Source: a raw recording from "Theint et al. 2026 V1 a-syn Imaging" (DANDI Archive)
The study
Lewy body dementias involve alpha-synuclein aggregates in cortical neurons and impaired visual perception. The authors inject primary visual cortex (V1) of Thy1-jRGECO1a mice with alpha-synuclein pre-formed fibrils, which seed aggregates, or a control solution, then image the awake mice through a cranial window over the following months.

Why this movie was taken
It is one of many recordings, spontaneous or during drifting gratings, collected to compare neuronal activity across mice and months. Here the head-fixed mouse faces a black screen, 4 months after injection, with no grating stimulus; the file does not say which injection it got. Two-photon imaging of upper-layer V1 shows jRGECO1a, a red calcium indicator that brightens in neurons and their processes when they fire; it does not report aggregates. Left: fluorescence. Right: dF/F in the same field against each pixel's 30th percentile, 0% black to +62% white; faint flickering grain is photon noise. Excerpt of 59.6 s, 150 frames, each averaging 4 raw frames taken at 10 Hz (0.4 s per frame), so fast events are blurred. Pixels 1.1 µm. Frames are rigidly aligned; motion in depth remains, bleaching is uncorrected, and the view may be rotated or mirrored.

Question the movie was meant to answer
How active are V1 neurons without visual stimulation, and does cortical alpha-synuclein pathology affect that activity?

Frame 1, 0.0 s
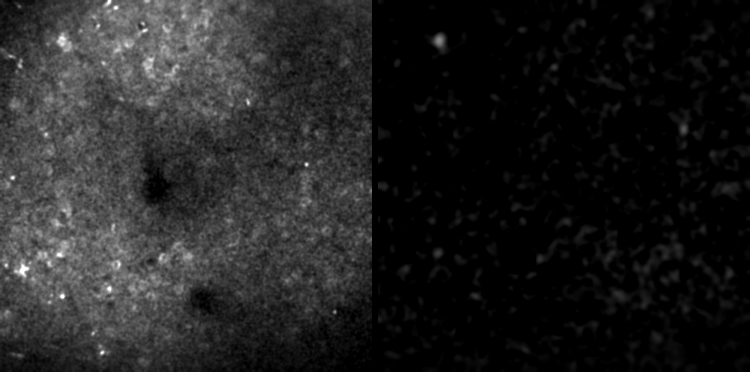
Excitatory neurons in upper-layer V1 sit in a dense mesh of dendrites and axons, the neuropil, and in this awake mouse both carry jRGECO1a. Each burst of spikes opens voltage-gated calcium channels. The sensor binds the incoming calcium and brightens within tens of milliseconds, then fades fast: in V1 of anaesthetised Thy1-jRGECO1a lines the signal halves in about 0.1 to 0.2 s (PMC6181368). A cell that stays bright over several frames is therefore probably still spiking, and dF/F follows very recent firing rather than single spikes. Facing a black screen, these cells are driven mainly by recurrent cortical input, thalamic input and arousal or movement. The recording asks how much they fire under those conditions, and whether seeded alpha-synuclein aggregates alter it; this mouse's injection is unknown, so one movie cannot settle that.

At the start the network is mostly quiet. Neuropil gives a diffuse resting glow, with some somata appearing as rings because the sensor is largely excluded from the nucleus. The dark patches are probably blood vessels or their shadows, and the small, steady-looking bright points could be processes or sensor accumulated in lysosomes, as reported for these lines. In dF/F one soma-sized spot stands clearly above baseline, matching a bright cell near the field's edge, which has probably just fired. Elsewhere only faint grain appears, with no coordinated population or neuropil event.

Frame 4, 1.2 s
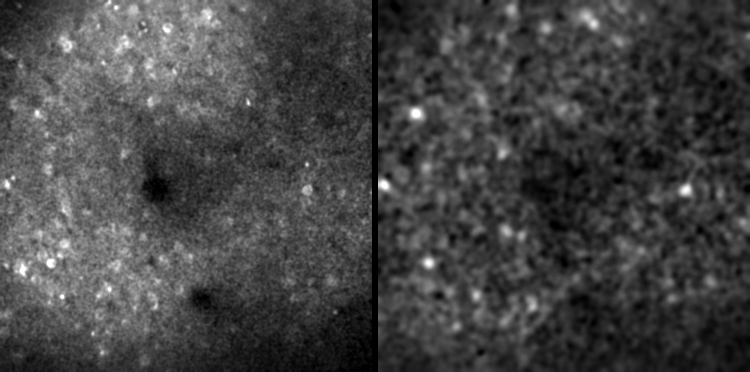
The network has shifted from isolated firing to a probable population event. The cell that was active at the start stays bright at 0.4 s and fades by 0.8 s, as expected when spiking stops and calcium is pumped out, while another soma brightens briefly. At 1.2 s several well-separated somata stand out together, and neuropil dF/F, which had crept up slightly, rises across most of the field but least around the dark, probably vascular, patches.

Neuropil pools calcium from many axons and dendrites, so its rise alongside scattered somata suggests shared input reaching the local circuit, with only some cells firing strongly. With no grating, a spontaneous recurrent burst or an arousal or movement signal is plausible, but behaviour is not shown. Some ring-shaped cells and an edge process dim as others appear, so a small shift in depth may account for part of the brightening; a mouse that moved could produce both.

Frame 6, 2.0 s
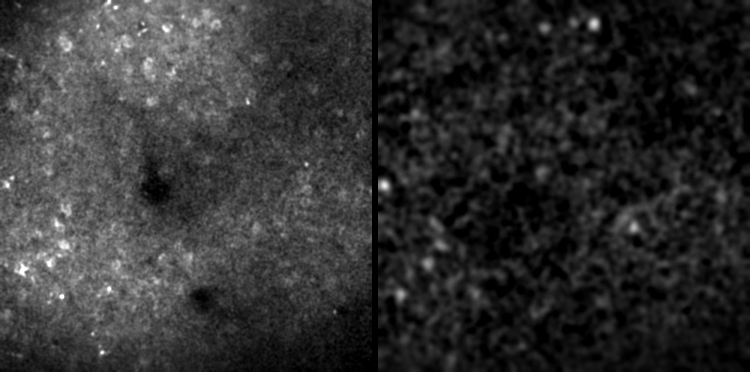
The brief population event is ending, and the circuit is returning to sparse firing. Neuropil dF/F falls stepwise, from about 13% at 1.2 s to 10% at 1.6 s and 6% at 2.0 s, so the shared input, if that is what it was, peaked briefly but has not fully faded. Somata did not follow one course: one cell that was bright at 1.2 s fades first, others come on strongly only at 1.6 s, and a cell at the field's edge stays active throughout. This staggering fits neurons each receiving different input, with some firing briefly and others repeatedly, more than a fully synchronous discharge.

One soma drops from bright to background within a single frame. jRGECO1a clears quickly enough in these mice for that, so the cell probably just stopped spiking. The tissue pattern outside the active cells does look slightly different at 1.2 and 1.6 s and is normal again by 2.0 s, so a small depth shift probably accompanied the event and may have altered which cells stood out. The steady bright points kept their brightness while neuropil rose, which argues against a change in illumination.

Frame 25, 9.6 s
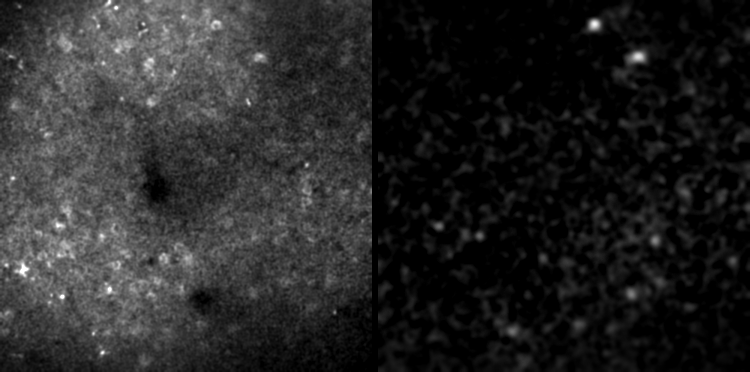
V1 went from the first event to a few strongly firing cells, through a second, slower swell of shared activity, and back to sparse firing. At 2.4 s two widely separated somata reach the top of the dF/F scale and stay strong at 2.8 s as neuropil sinks almost to baseline, so they fire without visible field-wide drive; one had also been bright at 1.6 s. From 3.2 s neuropil climbs unevenly. By 4.4 s it is raised across the field with hardly any soma standing out, and it peaks at 5.6 to 6.0 s with several somata active. At 6.4 s four of them fire strongly as it begins to fall. That order fits diffuse, largely subthreshold input building until a few cells were driven to spike, though neuropil also pools spiking axons and out-of-focus cells. It subsides by 7.2 s, and after a smaller rise the field is quiet at 8.4 s.

At 9.6 s two neighbouring somata are bright while the neuropil stays low. One was bright at 2.0 s and has been active again since 8.8 s; the other is one of the strong cells of 2.4 s and fired again at 6.4 s. Both thus fire in repeated bursts. Tissue structure stays stable through the swell, so a depth shift is an unlikely cause.

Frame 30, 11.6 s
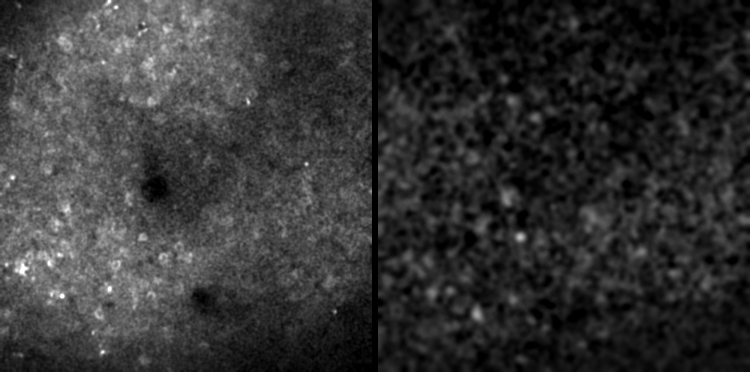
V1 fell into a field-wide lull, its deepest so far, then recruited scattered neurons as a third diffuse rise began. Both cells active at 9.6 s are at baseline by 10.0 s, when almost the whole field, neuropil included, sits at or below baseline, and it stays there at 10.4 s. Neuropil fluorescence is about 10% under its usual level while the steady bright points barely dim, so this is probably a real, brief withdrawal of shared drive rather than a change in illumination.

One soma starts faintly at 10.4 s and builds to 11.2 s, consistent with sustained spiking. A distant ring-shaped cell peaks at 10.8 s and is much weaker one frame later, more like a short burst. One of the 9.6 s pair reappears weakly, and a separate group lights at 11.2 s.

Neuropil jumps up together with the first somata at 10.8 s and keeps climbing, so by 11.6 s, when most of these cells have faded, it is higher still. Here somata and diffuse activity start together, within the 0.4 s resolution, and the diffuse part outlasts the strong firing. Tissue structure shows no matching change, so a depth shift is not needed to explain it. Arousal-linked input or recurrent spread remain possible; behaviour is not shown.

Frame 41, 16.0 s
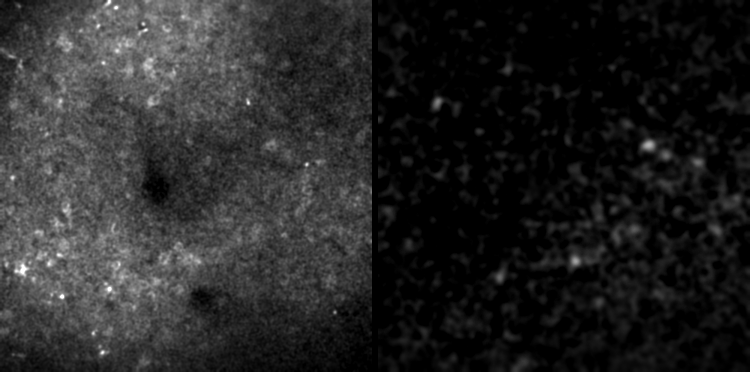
The third diffuse rise became patchy, then gave way to loosely staggered firing. At 12.4 s three somata fire toward one side of the field, inside neuropil raised more strongly than elsewhere, and others light farther off. That regional bias fits recurrent or common input to a local group, and whole-field motion alone would not easily explain it. At 12.8 s that bias is gone and strong firing passes to three separated somata near one edge of the field, one of them a far cell of 12.4 s. By 13.2 s that cell has faded while its middle neighbour continues and a soma elsewhere comes on. It returns weakly at 13.6 s as another soma strengthens, suggesting repeated bursts on individual schedules.

New cells then light sparsely at 14.4 and 15.2 s, and at 15.6 s two more flash strongly, one fading and one vanishing by the next frame, as brief bursts should with this fast sensor. One small spot recurs from 14.4 to 16.0 s beside a steady bright point, so it could be a process rather than a soma. At 16.0 s a few spots stay active, but nearly half of the field falls to or below baseline. Tissue structure looks unchanged, so this probably reflects weaker shared drive more than a depth shift.

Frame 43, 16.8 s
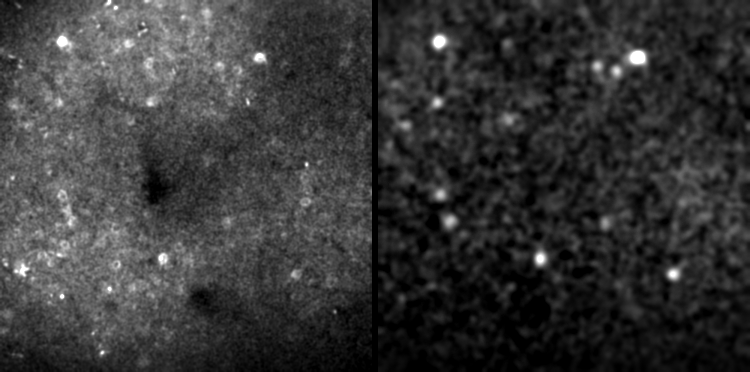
V1 has moved from the lull into another brief recruitment of many neurons, with two leading and a wider group joining within about half a second. At 16.4 s two distant somata fire strongly while neuropil is still low. Both stay bright at 16.8 s, when roughly ten more somata stand out and neuropil rises modestly, least toward one edge of the field. The number of cells is similar to 12.8 s and below that at 1.6 s, and neuropil stays well short of its level at 1.2 s. One newly active cell goes from background to the top of the dF/F scale within a single frame, with two weaker neighbours beside it, which fits a burst of spikes and perhaps shared local input.

Most spots of 16.0 s have faded, but the set is not new: one leader, the brightest cell and a few others were also active at 12.4 to 13.2 s, whereas none of the cells of 1.6 s takes part. The same circuit members are thus being called on again, perhaps through shared inputs or mutual connections. Tissue structure stays as it was, so this recruitment is probably neural rather than a focus effect. Arousal or movement-linked drive remains plausible but unseen.

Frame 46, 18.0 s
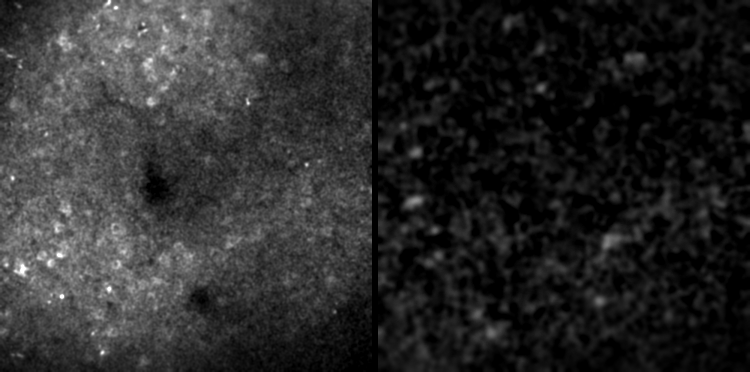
This recruitment is collapsing back toward sparse firing, and different neurons leave it at different rates. Most of the roughly twelve cells bright at 16.8 s are near background by 17.2 s, including strong ones. A single 0.4 s frame is ample for jRGECO1a to clear in these mice, so these cells probably stopped spiking together. The early leader at the field's edge declines over several frames and the cell that peaked at the top of the scale is almost as bright at 17.2 s. Both outlast sensor decay, so they probably kept spiking as the others fell silent. Another soma appears strongly only at 17.2 s and is weaker at 17.6 s, probably a brief late burst.

At 17.6 s the brightest signal sits about one soma's width beside the peak cell, with a weaker lobe left at the original site, so an adjacent neuron may have fired as the first declined. Field-wide dF/F sinks in small steps to its ordinary level by 18.0 s without a visible change in tissue structure, so fading shared drive is the simplest explanation.

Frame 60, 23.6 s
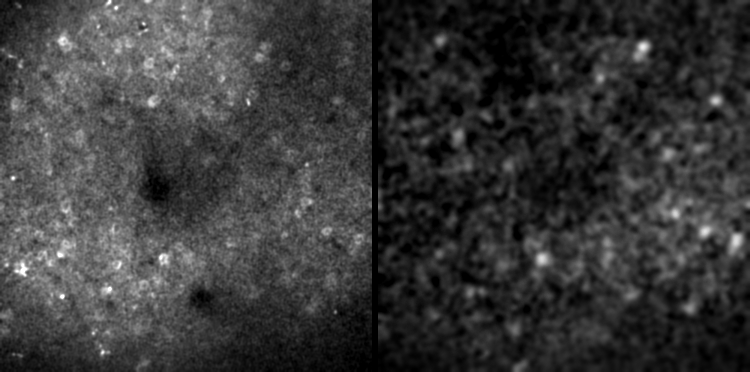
V1 sank into a lull between about 19.6 and 20.8 s, then regained shared activity in stages, strongest toward one side of the field. The last strong somata fade by 18.8 s. At 19.2 s neuropil recovers briefly and two somata fire, one strongly. By 20.0 and 20.8 s most of the field is below baseline, yet one soma fires at 20.0 s, another strongly at 20.4 s, and the latter is still active with a third at 20.8 s. The lull is therefore not complete silence: single cells can reach threshold with little shared drive. A few cells fire at 21.2 to 22.0 s as the background partly recovers, then it dips again by 22.8 s.

At 23.6 s neuropil rises within a frame and roughly eleven somata stand out, clustered on one side, where neuropil dF/F is about half again as high as on the other. This fits common or recurrent input to a local group. Two participants had already fired at 21.6 and 22.0 s, so the event probably recruits some already excitable cells. The tissue pattern changes slightly in this frame, so a small movement may have contributed, but the rise is too uneven for motion alone.

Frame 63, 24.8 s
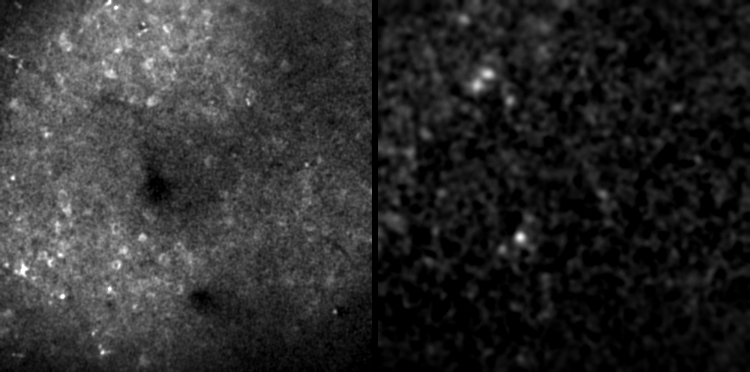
V1's local group event ended within about half a second, and activity has shifted to the opposite side of the field. Most somata that stood out at 23.6 s are faint or gone by 24.0 s, while the neuropil around them declines more gradually. By 24.8 s its overall level is ordinary again, but the balance has reversed: the side that led at 23.6 s is now the lower one. One participant far from that group stays bright through 24.4 s, and another cell appears only at 24.0 s and weakens next, so these neurons were probably spiking on their own schedules.

At 24.8 s two adjacent somata fire strongly after a faint hint at 24.4 s, and a distant soma lights abruptly with a weak neighbour beside it. The adjacent pair may share local input, though chance overlap is possible. Tissue structure is normal by now, so the change of side probably reflects where input is arriving rather than a tilt or shift of the tissue.

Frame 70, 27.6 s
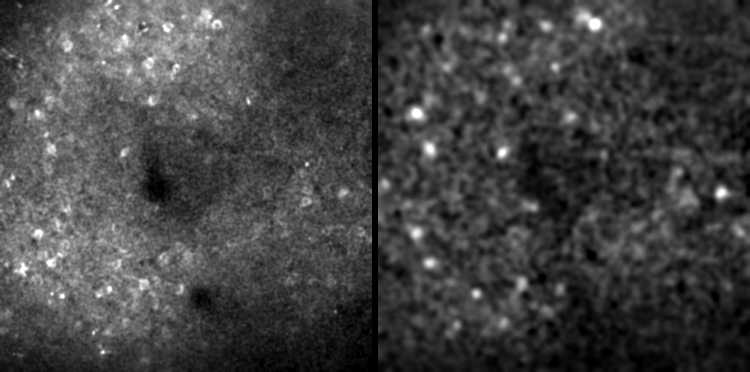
V1 spent about two seconds in a shallow lull from 25.2 s, then shared activity returned within 0.8 s in the widest recruitment of neurons so far. The adjacent pair disappears by 25.2 s, but one of its members returns at 26.4 and 26.8 s, so it probably fires in repeated bursts. The abrupt soma of 24.8 s is still active at 25.2 s, longer than this sensor's decay, so it went on spiking briefly.

At 27.2 s neuropil rises across most of the field while a few somata glow. By 27.6 s about twenty neurons stand out on both sides and neuropil nearly matches its 1.2 s level. One beside the vascular patch was already faint at 27.2 s; several others jump from background in a single frame. Diffuse input therefore seems to precede strong spiking here, as in the second swell.

The participants are largely familiar. About half of the cells seen at 1.6 s light again at the same sites, and none of those at 16.8 or 23.6 s does. A recurring group of co-activated neurons would explain this. A small shift to the same depth could also bring one particular set into focus, and the tissue pattern does depart slightly here, though less than at 1.2 s.

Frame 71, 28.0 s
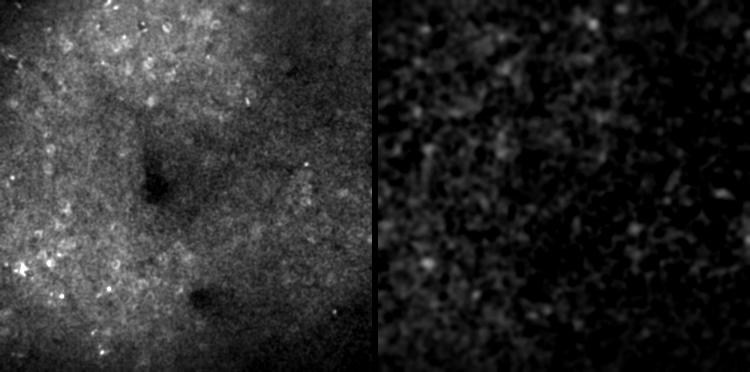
V1's broad recruitment ends within 0.4 s, and the circuit drops back to its ordinary level. The strongly active somata of 27.6 s lose most of their dF/F together, including the cell beside the vascular patch and the pair near the field's edge. A few keep a moderate signal, so they may still be spiking weakly. No new soma stands out.

Neuropil falls too, but unevenly. It stays weakly raised on the side with more of the active cells and sinks below baseline across much of the opposite side, as though shared drive lingered locally.

With a half-decay of 0.1 to 0.2 s, jRGECO1a in these mice should lose most of its signal over one frame once spiking stops. A near-uniform loss is therefore what a short, shared burst would leave, and the neurons probably fell silent almost together. That kind of ending is expected when common input is withdrawn or recurrent excitation is cut off by inhibition, which this sensor does not show.

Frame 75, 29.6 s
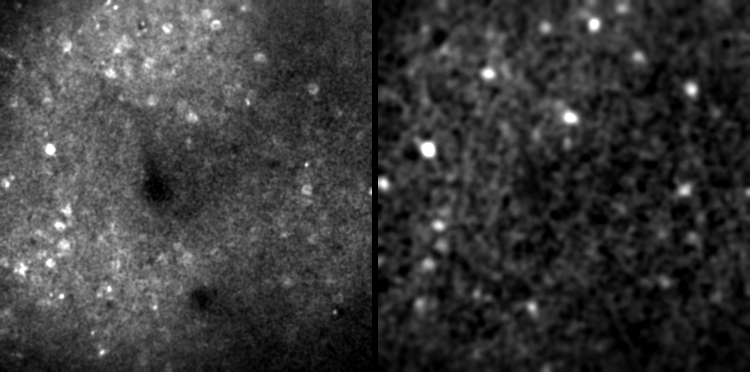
V1 passes through a quiet second and is then recruited broadly again, with a few neurons firing ahead of the wider network. At 28.4 s neuropil is low, with about a third of the field below baseline. At 28.8 s two nearby somata at the field's edge fire strongly while neuropil remains low. One of them, active since 28.0 s, stays bright through 29.6 s, which fits sustained or repeated spiking; its neighbour is weaker by 29.2 s, still longer than one burst would leave. Another soma, far from them, lights at 29.2 s and persists.

At 29.6 s about eighteen somata stand out across the field and neuropil rises with them within one frame, unlike at 27.2 s, when it rose first. Shared input onto already excitable cells is plausible. Several participants, including the brightest cell and the leader at the edge, also fired at 27.6 s and at 1.2 to 1.6 s, which strengthens the idea of a recurring group. The tissue pattern drifts from its usual look between 28.8 and 29.6 s, so a small depth shift probably accompanies this event too and may help decide which cells are seen. It begins before the event, however, while the spot count is still low, so it does not by itself produce the spots.

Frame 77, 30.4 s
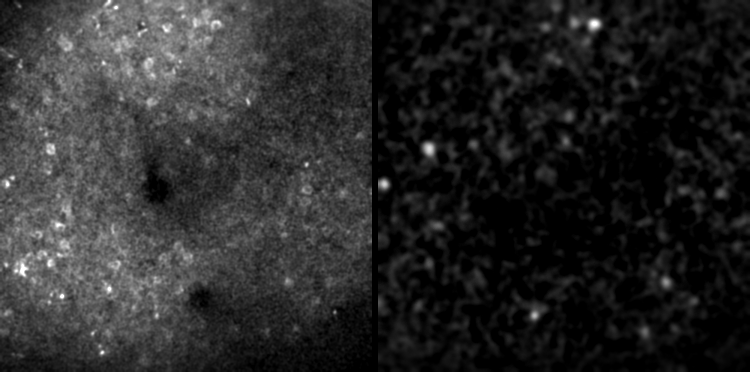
V1's broad recruitment is ending over about 0.8 s, and its neurons leave it at different rates. Neuropil falls in two steps to near its baseline by 30.4 s, so shared drive has probably faded. The brightest cell stays at the top of the scale at 30.0 s and is only partly dimmed at 30.4 s. Since the sensor should lose most of its signal in one frame, this cell was probably still spiking, as was another strong participant at the field's margin that weakens more slowly.

Two others are almost gone by 30.0 s, which one short burst at 29.6 s would produce. The tissue pattern also moves partway back toward normal at 30.0 s, so a small return shift in depth may have removed part of some signals.

Not every cell follows the group. The early leader at the field's edge is still bright, active since 28.0 s, which suggests repeated spiking. One soma, weak at 29.6 s, strengthens at 30.0 s as neuropil falls, probably firing on its own schedule.

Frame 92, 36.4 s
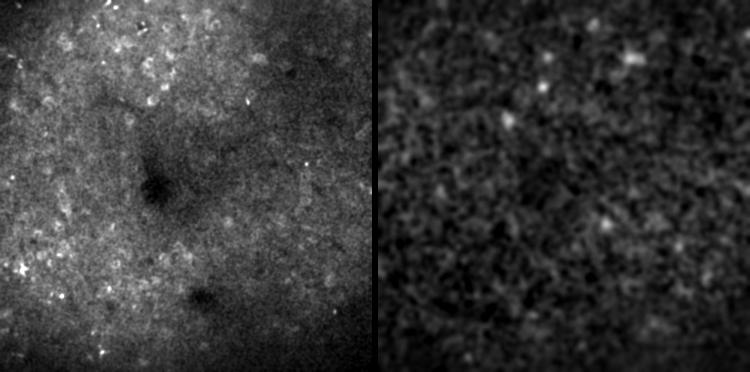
V1 spends about five seconds in sparse, staggered firing before diffuse activity rises again, this time with modest recruitment. At 31.2 s much of the field is low, yet one soma fires strongly. It is at baseline by 32.4 s, flickers weakly around 33.2 to 34.0 s, and is strong again at 34.4 and 35.6 s, which fits separate bursts. Another, bright at 30.4 s, waxes and wanes but is still active at 32.4 s, so it was probably spiking repeatedly. A third peaks twice, at 34.0 and 35.2 s, the second time with neuropil low, so it needs no visible field-wide drive. A fourth fires strongly at 32.8 s and little afterward until a weak return at 35.2 s.

Neuropil swells weakly at 33.6 to 34.0 s and subsides by 34.4 s. By 36.4 s it has risen more strongly across most of the field, with about seven somata standing out. One appears at the same site as signals at 30.8 and 33.6 s, suggesting intermittent firing, and now looks broader, perhaps joined by a neighbour. Tissue structure is stable, so the rise with few strong cells fits largely subthreshold input, or spiking in axons and out-of-focus neurons, better than a depth shift.

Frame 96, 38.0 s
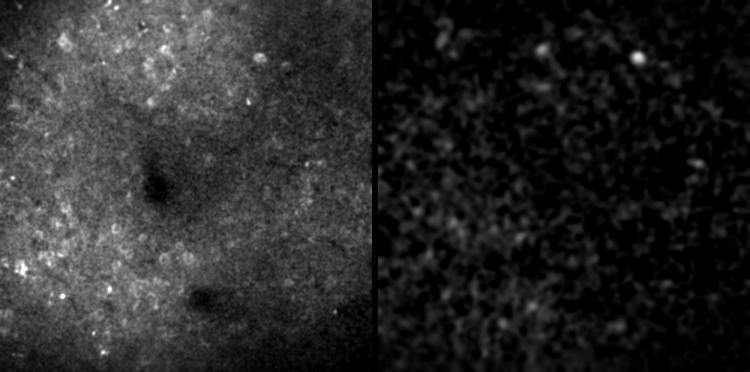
V1's diffuse event gives way to staggered firing and then quiet, while one neuron stays active throughout. The broad signal of 36.4 s stays bright in every frame and is compact and round by 38.0 s, even as neuropil sinks. With a sensor that loses most of its signal in one frame, this means sustained or repeated spiking by one cell for about 1.6 s; the earlier breadth was probably a brief neighbour or smear.

The other strong somata of 36.4 s fade by 36.8 s, as single short bursts should, while neuropil declines more gradually. On the opposite side, one soma is faint at 36.8 s, peaks at 37.2 s, remains bright at 37.6 s and is gone by 38.0 s, a plausible burst lasting about a second. Several others stand out for a single frame only.

At 37.6 s neuropil briefly recovers around a few newly active cells, one of which persists weakly. It then drops at 38.0 s to a low level, with about a third of the field below baseline. No clear change in tissue structure marks this fall, so reduced shared drive probably explains most of it.

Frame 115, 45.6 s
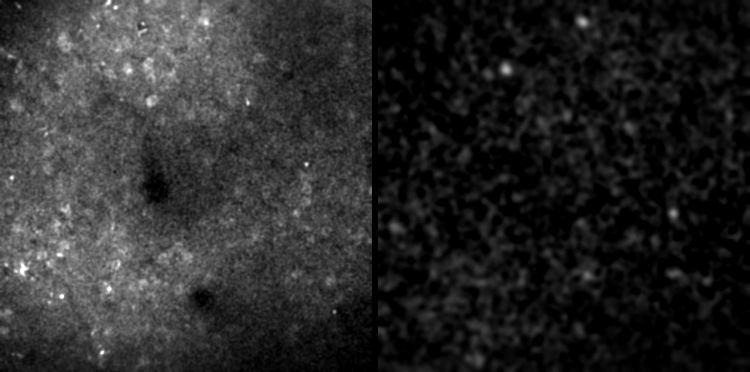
V1 alternates between diffuse activity and lulls for several seconds without recruiting a large group, while single neurons fire strongly in between. The soma active throughout the last event is back at baseline before 39.2 s, so its run of spiking has ended. Neuropil has meanwhile risen, with only a few weakly active somata. It peaks at 40.0 s and by 40.4 s is about twice as strong on one side as on the other, again compatible with mostly subthreshold input, locally biased.

As it fades, one soma at the field's edge fires strongly at 40.8 s and another near the second dark patch at 42.4 s, when about half the field or more is below baseline. Neuropil partly recovers at 43.2 s and two more somata fire at 43.6 s, then it falls furthest at 44.0 to 44.4 s. That recovery rules out bleaching as the sole cause of the lulls.

By 45.6 s a faint background has returned and three separated somata are active. Two match weaker signals at 38.8 to 39.6 s, suggesting intermittent firing, and the third has been active since 44.8 s, through the end of the lull. Small, changing sets of cells thus fire even when shared drive looks weak.

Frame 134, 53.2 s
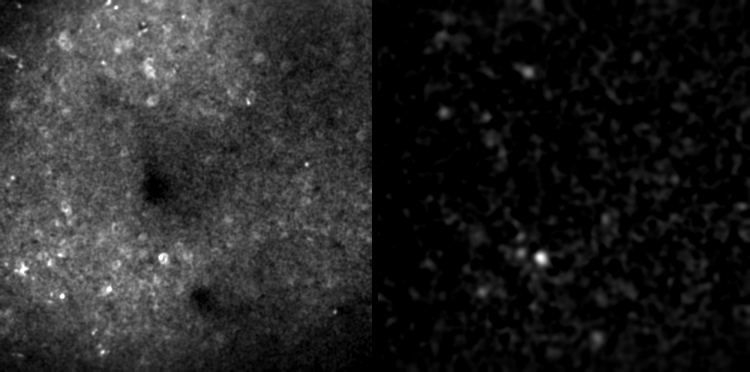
V1 drops from sparse firing into a lull about as deep as that at 10.0 s, recovers a weak diffuse activity, and then fires mainly one strong neuron at a time. Different cells dominate in turn: a soma at the field's edge at 46.8 s, another on the same side reaching almost the top of the scale at 47.6 s, and a third near it at 48.0 s, the last two while neuropil is low. From 49.2 to 50.0 s about nine tenths of the field is below baseline, with hardly any soma visible. Tissue structure looks normal, so this is probably a real loss of drive, as at 10.0 s.

Recovery begins locally, with weak neuropil and a few cells on one side at 50.4 to 51.2 s, and spreads more widely by 52.0 s, though only to the usual level. As it subsides, separate somata take over frame by frame: one near the top of the scale at 52.4 s, another at 52.8 s, and a third that was already active at 52.0 s and is brightest at 53.2 s. Renewed spiking with little shared drive is the likely explanation. Another soma, active at 46.4 to 47.6, 48.4 and 52.0 s, fires intermittently, as it has since the start of the recording.

